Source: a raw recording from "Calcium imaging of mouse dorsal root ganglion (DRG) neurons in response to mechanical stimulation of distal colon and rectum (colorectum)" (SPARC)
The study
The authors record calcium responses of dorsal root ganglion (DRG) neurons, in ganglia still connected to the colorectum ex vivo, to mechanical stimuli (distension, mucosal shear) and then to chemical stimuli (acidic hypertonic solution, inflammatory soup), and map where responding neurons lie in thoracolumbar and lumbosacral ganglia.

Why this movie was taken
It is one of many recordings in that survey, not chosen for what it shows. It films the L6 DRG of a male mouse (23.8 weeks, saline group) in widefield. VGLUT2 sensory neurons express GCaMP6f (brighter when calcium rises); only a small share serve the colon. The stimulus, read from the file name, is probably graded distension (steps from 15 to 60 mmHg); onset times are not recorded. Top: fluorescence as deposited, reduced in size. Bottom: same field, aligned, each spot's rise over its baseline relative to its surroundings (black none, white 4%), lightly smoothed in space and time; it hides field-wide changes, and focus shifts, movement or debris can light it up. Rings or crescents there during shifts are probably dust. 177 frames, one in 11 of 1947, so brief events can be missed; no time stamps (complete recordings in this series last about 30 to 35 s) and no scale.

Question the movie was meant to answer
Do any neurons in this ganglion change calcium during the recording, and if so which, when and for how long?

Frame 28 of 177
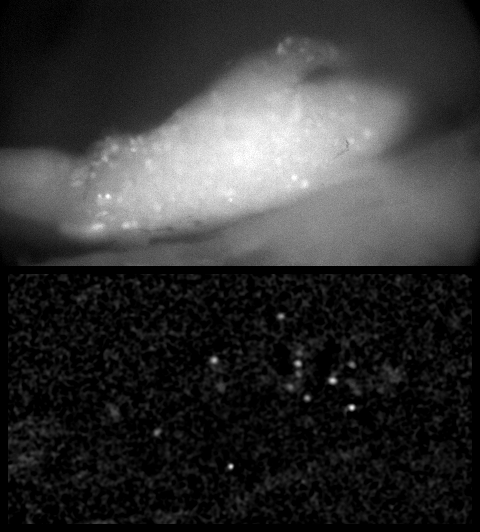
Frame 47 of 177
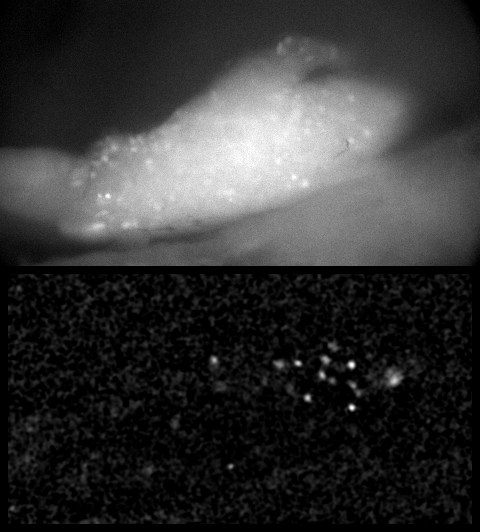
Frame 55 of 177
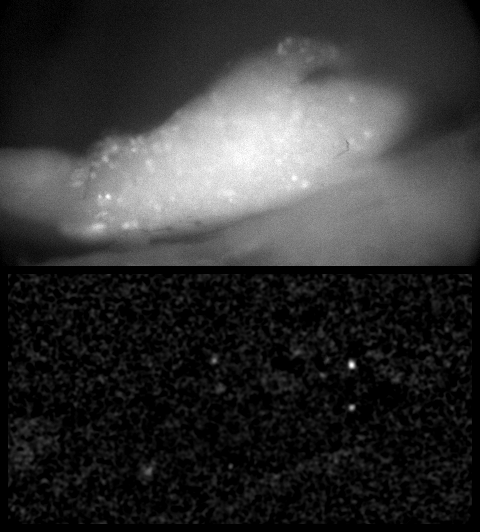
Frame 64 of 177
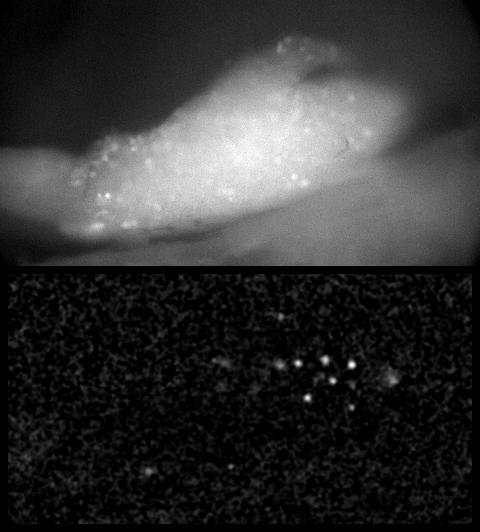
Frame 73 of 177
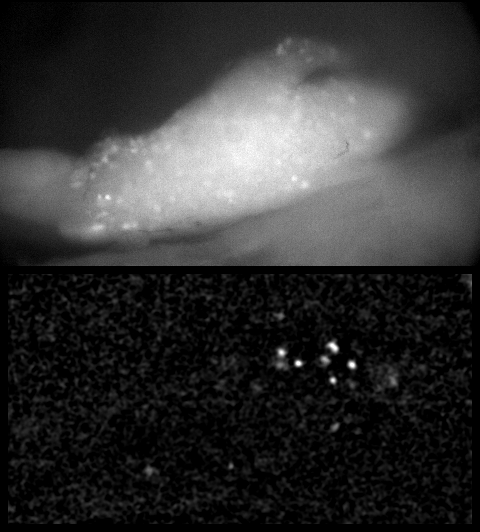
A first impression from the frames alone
The responding population is largely exchanged between the first and fourth steps. Frames show four evenly spaced epochs with different active sets. The soma across the thread, the central cell and one cell nearer the middle brighten in steps 1 to 3. In step 4 they are absent or only faint and late. One soma toward the middle starts in step 2, two deeper ones start in step 3, and all three remain active in step 4. Known: pelvic colorectal afferents include low- and high-threshold stretch-sensitive classes. Rising pressure should add cells, so losing the early cells at the probable highest step needs explaining. Inference: adaptation or fatigue across steps, spikes failing to invade the soma at high rates, endings unloaded or compressed at high stretch, or somata leaving focus. Nearby resting somata keep their contrast, which weakens the focus explanation.

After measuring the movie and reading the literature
Three early-responding gut nerve cells fade by step four
During four probable stretch steps of the mouse colon, three nerve cells that answered the first three strongly answered the fourth weakly or not at all while several neighbours kept answering, and why they faded is not known because no pressure was recorded.

The decisive tests cannot be run: there is no pressure trace, wall measurement, spike record or reversed step order. What follows is about three cells in one recording of one ganglion.

The movie has four epochs of about 5 s, as in the authors' protocol. I realigned the raw panel and measured each soma against its surroundings. A soma across the dark thread gives 19, 19, 15 and then 3 grey levels; the central cell 16, 19, 20 and 6; a third 8, 13, 13 and 1. Three others join in step 2 or 3 and stay on. Of nine spots active in at least two of the first three steps, three fall below 40% in step 4 and four stay above 70%. After drift correction it is three and four of seven. The thread cell and the third cell are lost under every setting; the central one only after drift correction.

Some measurements cut against this. The thread cell's baseline drifts down, and it and the central cell recover partly late in step 4. Measured from the gap before each step, the thread cell is uneven and one cell I call kept shows no rise. Steps 1 and 4 share few active cells (0.22-0.33), but mostly because cells join in steps 2 and 3. 'Largely exchanged' is too strong.

Processing is an unlikely source. I used raw fluorescence, not the contrast panel. Keeping one frame in 11 leaves about 27 samples per step, so it could hide brief events but not a 5-s response. Projection of out-of-focus light could mix neighbours; the ring subtraction reduces this but does not exclude it. Resting spots kept their contrast (slope 1.02), and the same test detects other focal planes.

In Lyr1_2, at the same plane, none of ten step-1 cells here was active at step 1; five were active only late and four were silent. Since all shifted the same way, that run probably had a weaker effective stimulus. So it does not show that the fading cells can answer the greatest stretch, and a fixed decline at high stretch stays open at about 15%. At the other planes some early-active spots also fade, 2 of 8 and 3 of 6, but not the same set.

Adaptation or a changing wall is the best account, at about 50%, with spike failure or a different stimulus behind it. Nearest in print is bladder work reporting hysteresis and fibres that decline at high pressure. The source text read does not mention it. What is left is a small new case in colorectal somata.

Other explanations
1. Fixed non-monotonic tuning, silent at the greatest effective stretch: about 15%. For: A in Lyr2_2 is 4.1/0.1/0.1/2.2; if Lyr1_2 was a weaker stimulus, its step 4 may equal an early step here, so A and C being largest there does not exclude this. Against: A partly returns in step 4 of Lyr2_2, and late in step 4 here.
2. Spike failure after heavy firing: about 15%. For: A and C fire at Lyr1_2 step 4 after being nearly silent in steps 1-2. Against: late partial recovery; spared active neighbours; stated maximum rates of about 5 Hz.
3. Different or faulty stimulus delivered in this run: about 15%. For: active spots 12/12/14/12 here against 0/1/4/15 in Lyr1_2, 0 of 10 step-1 cells shared; index 3 is a shear file in Lyr0 and Lyr2. Against: it must also be selective to spare neighbours. Not testable.
4. Focus or movement of single somata: about 4%. Against: resting spots slope 1.02; movable readout shows the same loss. Single-cell depth change not excluded.
5. Noise or bleaching: about 1%. A's baseline drift is real, but C has none and still falls from 12.2 to 0.3 after detrending.

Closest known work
PMC4983075 (opened), nearest: cat bladder pelvic afferents in sacral ganglia show hysteresis; its introduction says some fibres decrease or plateau at high pressure and that rates depend on prior activity. Differs in organ, species and method. Left as new: only that it is seen in mouse colorectal somata imaged side by side, 3 cells fading while neighbours do not, cause unknown.
PMC6513768 (opened): same preparation, 791 afferents, 5-s steps, four classes; calls stimuli reproducible; no top-step loss in passages read.
PMC13254814 (opened): mouse bladder; a plateauing type and a rare constitutively firing type inhibited by noxious pressure.
PMC6288476 (passages): pelvic muscular afferents adapt more slowly than splanchnic ones.
PMC3791392 (passages): mouse colon endings under stretch, muscle paralysed; nothing on loss at high stretch in passages read.

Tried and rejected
My first draft said Lyr1_2 excludes cells silenced by the strongest stretch. A check shows that all early cells shifted later there, so that inference is withdrawn. Focus loss, lateral movement, and bleaching do not explain C. Shear class does not separate the losers: B and C respond, A does not; shear vs step 1 rho 0.08, but shear vs step 4 rho 0.40, p = 0.024, uncorrected for four tests. Lyr1_2 step 4 does not predict any step here (rho 0.05-0.24). Z-scores in a check used unsubtracted contrast and are not relied on. A check failed and was replaced by a check. Searches found no direct match.

